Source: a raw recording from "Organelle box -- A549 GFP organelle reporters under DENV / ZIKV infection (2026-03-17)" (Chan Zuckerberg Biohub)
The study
Live A549 human lung adenocarcinoma cells, each well carrying one GFP-tagged organelle marker, were imaged in 3D every 6 h on a spinning-disk confocal, in two uninfected wells, one Dengue-virus well and one Zika-virus well.

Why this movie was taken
It is one of 9 fields from Dengue well C1 with the NPM1 marker; 8 Zika and 18 uninfected fields share its layout and fixed contrast. It was not chosen for what it shows. Left: GFP-tagged NPM1, a nucleolus marker, as a maximum projection that may not span the cells' whole depth (gamma 0.7; brightest parts can saturate). Right: label-free phase reconstructed from brightfield, one plane of the same field. Five frames, at 0, 6, 12, 18 and 24 h after the first; filming began a few hours after virus was added, dose not given. 0.353 µm per pixel. No channel reports which cells are infected. Cells can move, divide or detach unseen between frames. Bleaching, drift and focus are uncorrected. Fields of one well may overlap and are not independent replicates.

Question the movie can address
Over 24 h in a Dengue-exposed well, do the NPM1 signal, cell shape or cell number change, and does any change differ from uninfected wells?

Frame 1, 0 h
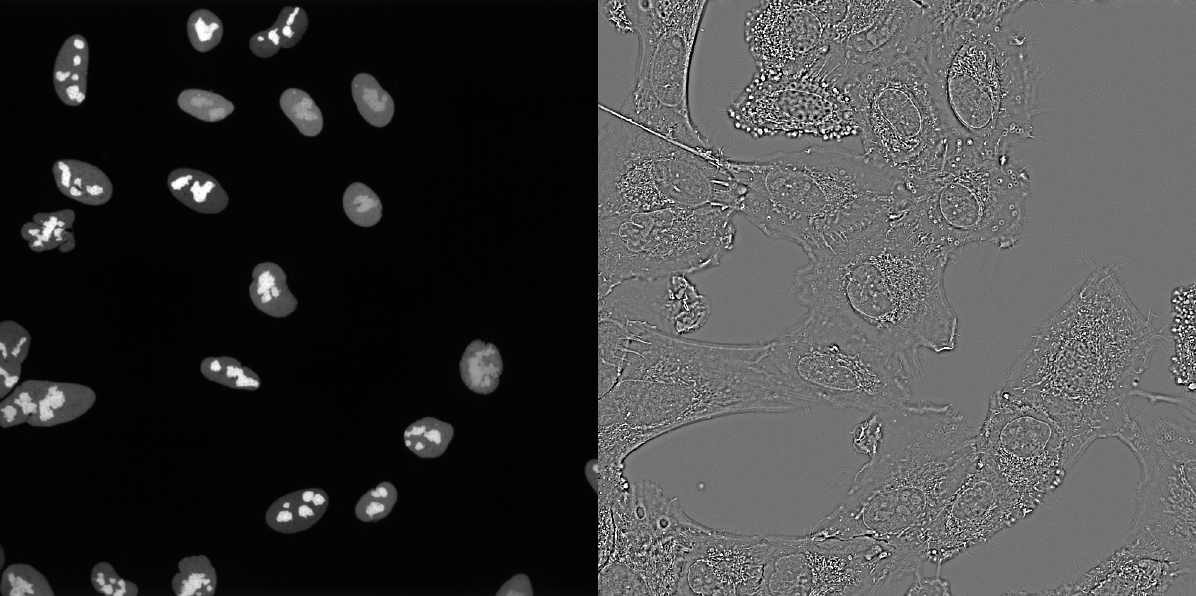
These A549 cells are lung epithelial cells whose nucleoli transcribe rRNA and assemble ribosomal subunits. NPM1 oligomerizes and binds RNA and proteins there, condensing in the nucleolus's outer, granular component while exchanging with a nucleoplasmic pool, so GFP-NPM1 reports how that partition is held. Dengue replicates on ER membranes in the cytoplasm, but in other work its capsid protein carries nuclear localization signals and its polymerase can reach the nucleolus [PMC5294983]. The experiment asks whether exposure disturbs nucleoli, cell shape or survival.

At this first time point, most of the roughly two dozen nuclei hold NPM1 in compact, irregularly lobed nucleoli above a dim nucleoplasm, as expected where ribosome production is active. Five nuclei differ, four of them neighbours: their nucleolar signal is about half the typical level, yet their nucleoplasm is about a third brighter. Low expression alone would not raise the nucleoplasm, so NPM1 has probably shifted out of the nucleolus, perhaps through reduced rRNA synthesis, stress or a recent division. Infection is not needed to explain them: at this time such nuclei make up none to a quarter of the nuclei in four uninfected fields.

Most cells are flat and spread, in a loose sheet with open gaps. One of the diffuse-NPM1 cells is densely granular with a beaded margin, whereas others remain spread, so diffuse NPM1 does not simply mean dying. One other nucleus is strongly multilobed.

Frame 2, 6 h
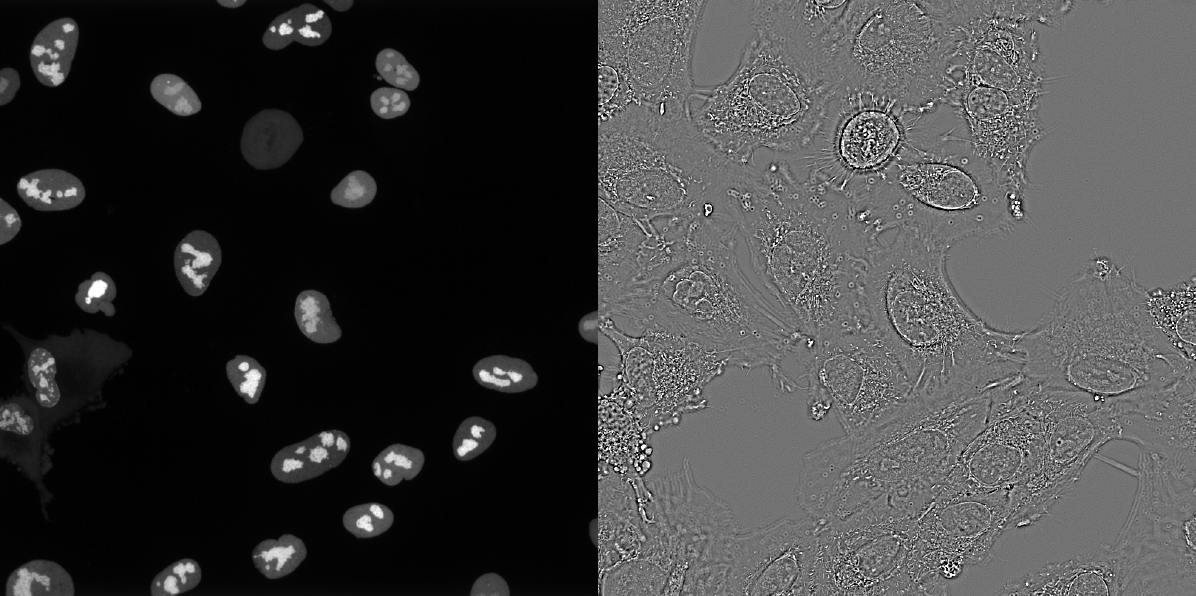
The population is still growing 6 h on, to about 29 nuclei: one cell has rounded up for mitosis near where a diffuse-NPM1 nucleus stood, held to the substrate by retraction fibres. Its NPM1 fills the whole cell with a dark central bar, which fits a metaphase plate. In other work CDK1 phosphorylates NPM1 in mitosis [PMC4032110], and this, with the halt in rRNA synthesis, disperses nucleoli.

Two neighbouring cells at the left edge have fragmented, speckled nucleoli and NPM1 haze in spread cytoplasm. They are most likely recent daughters rebuilding nucleoli from small bodies and still importing NPM1: uninfected wells contain paired cells with the same speckles and haze, and beaded, granular margins occur there too.

Diffuse NPM1 can be reversible. The outlying diffuse nucleus, if correctly matched, now holds compact nucleoli above a dimmer nucleoplasm, with its area and total NPM1 almost unchanged, so NPM1 has moved back rather than been replaced. Two clustered diffuse nuclei appear to persist, making recent division a less likely explanation for them; the beaded cell now looks flatter, so it was not clearly dying. Nearby, two small, adjacent diffuse nuclei are probably daughters of another. The multilobed nucleus, if correctly matched, is smaller with a consolidated nucleolus. Most cells keep compact nucleoli, with no clear loss of cells, so no well-wide dengue effect shows yet.

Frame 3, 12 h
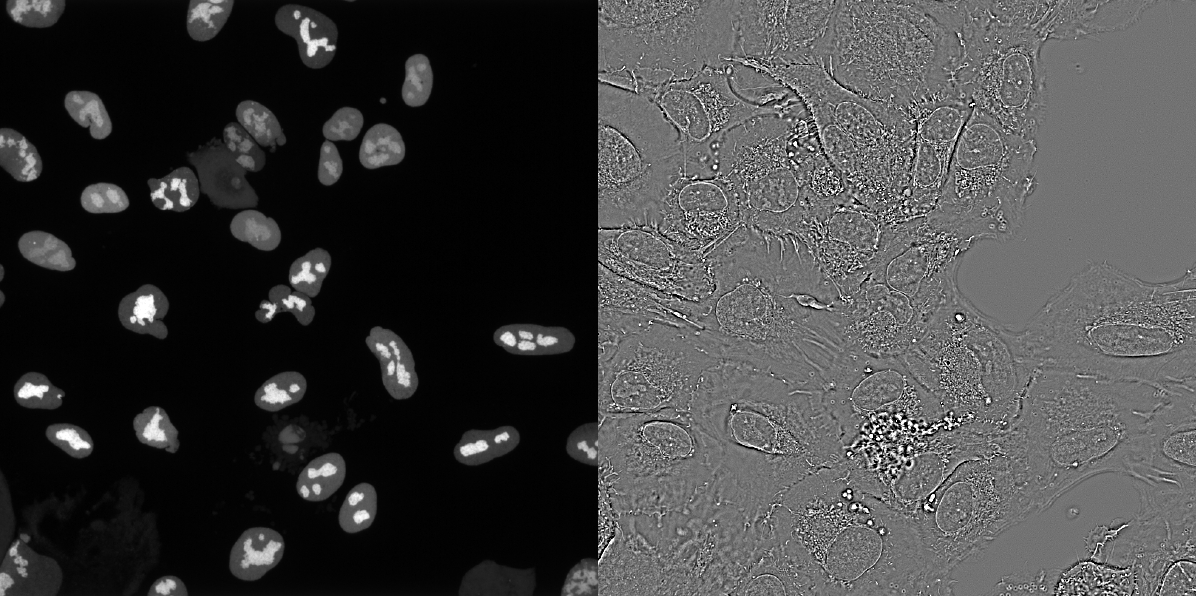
The population keeps growing, to about 36 nuclei from 29 by division, migration or both, while a few cells fail to hold NPM1 in the nucleus. The metaphase cell is no longer rounded and has probably divided. Close to where it stood, an angular, spread cell now holds NPM1 throughout, at about the level of the metaphase cell, around one small body only 3 µm wide and barely brighter than the cytoplasm. It may be a daughter that has built little nucleus after an abnormal mitotic exit; an interphase cell with a leaky nucleus is the alternative. At the lower edge another contracted cell with even, cell-wide NPM1 and no visible nucleolus is probably in mitosis.

In the lower centre, one cell is coarsely vesiculated, its nuclear NPM1 has faded to a dim patch, and weak signal lies in its ragged cytoplasm. It is probably dying, with a failing nuclear envelope.

Diffuse-NPM1 nuclei have risen to about nine, mostly clustered in the upper half. Daughters inheriting a low-partitioning state or a shared local stress would fit. Infection spreading locally is not required, because at this time two uninfected fields show about a third of nuclei in this state and two show none. Most other cells keep bright nucleoli, and a single dying cell cannot be attributed to dengue.

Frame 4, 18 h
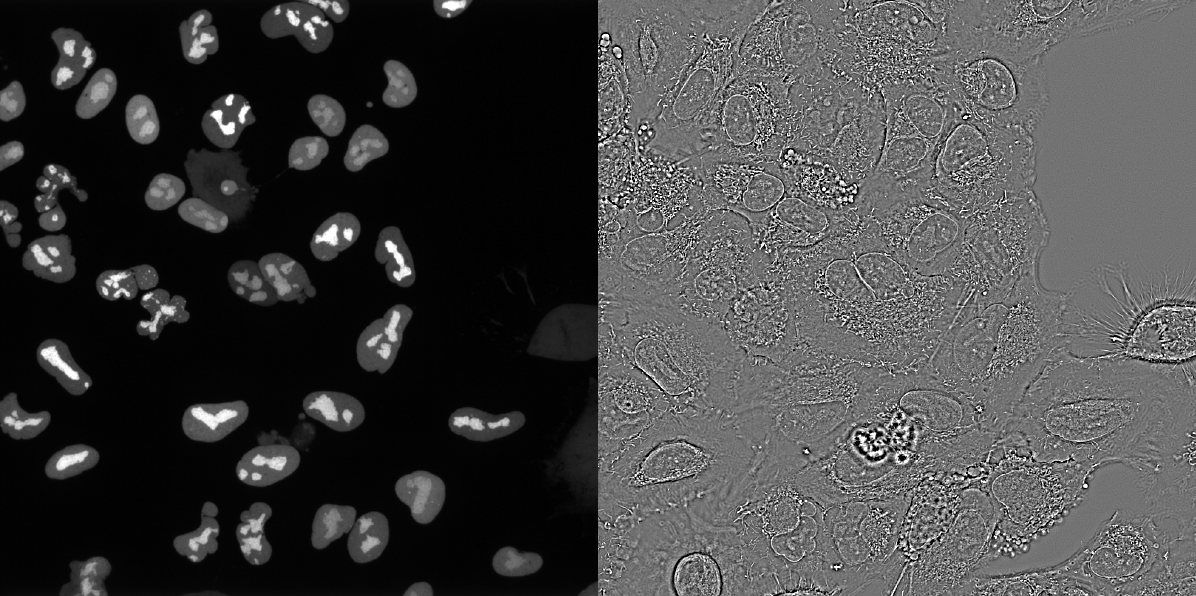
The sheet keeps growing, to about 44 nuclei from roughly 36, while two damaged cells diverge. The vesiculated cell has died: it has collapsed into refractile globules with only traces of NPM1, as in apoptosis, and its neighbours look intact. The angular cell, by contrast, is starting to concentrate NPM1. Its small body has grown from about 3 to 5 µm, carries a brighter spot like a nucleolus, and has gone from 1.4 to about 3.5 times the cytoplasmic level, as expected of a small nucleus gaining import. A thin NPM1-bearing thread runs from this side of the cell toward a neighbouring nucleus, so a chromatin bridge left by a faulty division is plausible.

At the right edge a cell is contracted on splayed retraction fibres. Its dim, cell-wide NPM1 is crossed by a dark bar, which fits a metaphase plate.

Diffuse-NPM1 nuclei number about a dozen, roughly a third of those scored, scarcely more than 6 h earlier. That suits inheritance through division better than fast-spreading infection, and uninfected fields range from none to almost as many.

On the left, several nuclei are lobed, with small satellite nuclei and NPM1 speckles. Faulty chromosome segregation is a probable cause, though stress could contribute; such nuclei are at least as common in uninfected wells. Most nucleoli remain compact, so a dengue effect is still unproven.

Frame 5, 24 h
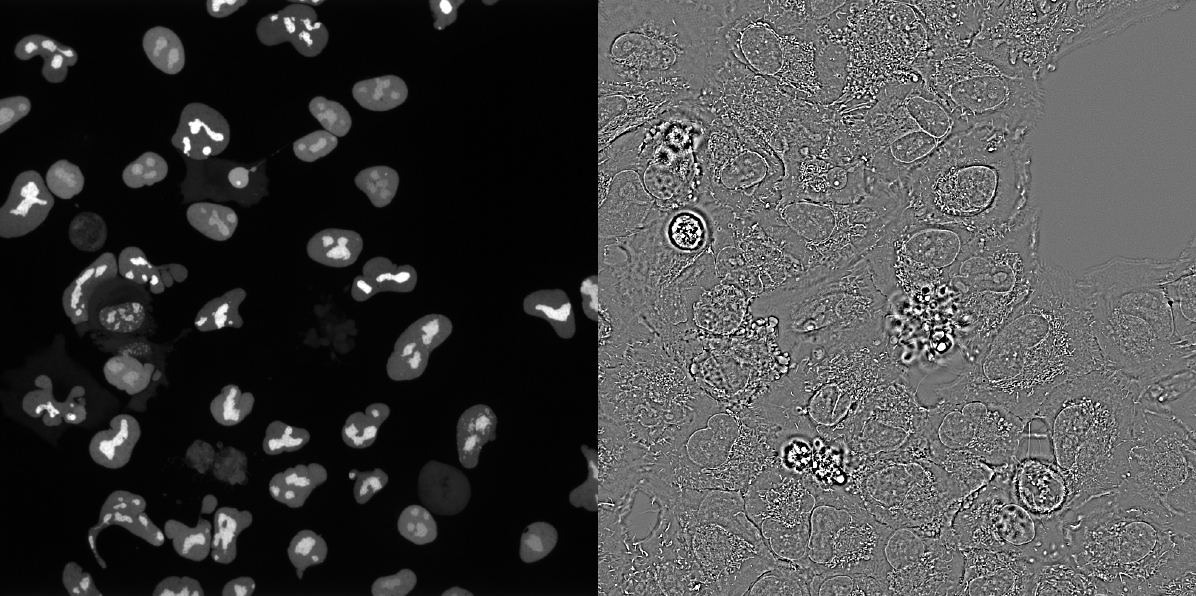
Cell death has become more frequent, though the sheet still adds a few nuclei (about 47 from 44). Three clusters of refractile globules now lie in the sheet, at least two of them new, one with only dim NPM1, as in apoptosis. A small, round, highly refractile cell with faint, mottled NPM1 is probably dying too. The lower cluster could be a new death or the earlier corpse displaced. Four uninfected fields at this time show no such collapsed corpses, so death is the change here most worth linking to exposure, although infection of these cells is unmarked. Near the lower cells, a smooth, rounded cell with cell-wide NPM1 and a dark centre is probably in mitosis.

The angular cell has regained much of its nuclear confinement. Its body is now a round nucleus 7 µm wide with a bright inner spot, about 15 times the cytoplasmic level, while cytoplasmic NPM1 has fallen to under half. The thread still reaches toward the same neighbour, so the small nucleus can import and retain NPM1 despite it.

Lobed, bent nuclei are common on the left and below, one drawn into a thin tail, yet most keep compact nucleoli. A similar share of nuclei is lobed in uninfected wells, so crowding and segregation errors suffice. On the left, two speckled nuclei in NPM1 haze are probably new daughters, as in uninfected wells; a strongly lobed nucleus nearby also sits in haze and may have followed a faulty division.

Diffuse nuclei remain about a dozen, arguing against spreading nucleolar disruption.

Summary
A549 nucleoli hold NPM1 in a condensed phase that exchanges with the nucleoplasm, while the nuclear envelope and import keep the rest out of the cytoplasm. Most cells kept this arrangement for 24 h. The sheet filled its gaps as nuclei rose from roughly two dozen at 0 h to about 29, 36, 44 and 47 at successive 6 h steps, with mitotic cells showing that division contributed. Rounded cells at 6 and 18 h had released NPM1 throughout, each with a dark bar fitting a metaphase plate.

A minority held NPM1 diffusely in the nucleus: about five cells at 0 h, nine at 12 h and a dozen at 18 and 24 h. One of the first five, if correctly matched, had compact nucleoli again by 6 h. From 12 h, one angular cell held NPM1 throughout, around a single small body; that body then grew from about 3 to 7 µm and concentrated NPM1 while the cytoplasm dimmed, so confinement was largely restored by 24 h. A vesiculated cell at 12 h had collapsed by 18 h, probably by apoptosis, and more refractile corpses appeared by 24 h. Lobed nuclei and small satellites were evident from 18 h.

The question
The movie answers this partly, compared with four uninfected fields from two wells. Cell number about doubles here and rises about 1.8-fold there, though migration and drift may contribute, so exposure has not stopped growth. Most nucleoli stay compact. Diffuse nuclei make up about a sixth to a third of scored nuclei here. Uninfected fields range from none to just over a third, and a second dengue field has about a tenth to a fifth, so this state varies by field and is not a dengue signature. Lobed nuclei rise to about a third at 24 h here and are equally frequent without virus. Death differs most: three collapsed corpses and one round, probably dying cell at 24 h, against no such corpses in the four uninfected fields. A second dengue field also lacks collapsed corpses at 24 h, infected cells are unmarked, some uninfected fields are sparser, and few wells were compared, so this is a lead rather than an established effect. All eighteen uninfected fields, scored blind and matched for density, are needed.

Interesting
1. The angular cell's small NPM1 body appears joined by a thin thread to a neighbouring nucleus at 18 and 24 h, and the cell first appears beside the site of the 6 h metaphase. It may be a daughter that received little chromatin, joined to its sister by a chromatin bridge, building a small nucleus that regained NPM1 over 12 h. That explains falling cytoplasmic signal better than a leaky envelope. Confidence is moderate for slow nuclear recovery, low to moderate for the bridge and parentage; DNA, lamin and BAF staining with filming every few minutes would test it.

2. Diffuse-NPM1 nuclei cluster more than chance at every time point, suggesting a state shared by related or neighbouring cells, such as lower rRNA synthesis. From 6 h their total NPM1 is also lower, but weaker expression alone would not brighten the nucleoplasm, and one apparent recovery shows the state need not be fixed. Confidence is moderate for clustering, low for cause. Lineage tracking, nascent-RNA labelling and dengue antigen staining would separate inheritance from infection.

3. Lobed nuclei, one with a drawn-out tail at 24 h, suggest missegregation or crowding. Their similar frequency in uninfected wells makes a viral cause unnecessary, although a rare extreme form could still differ. Density-matched controls, lamin and tubulin staining, and viral double-stranded RNA staining in the same cells would discriminate.

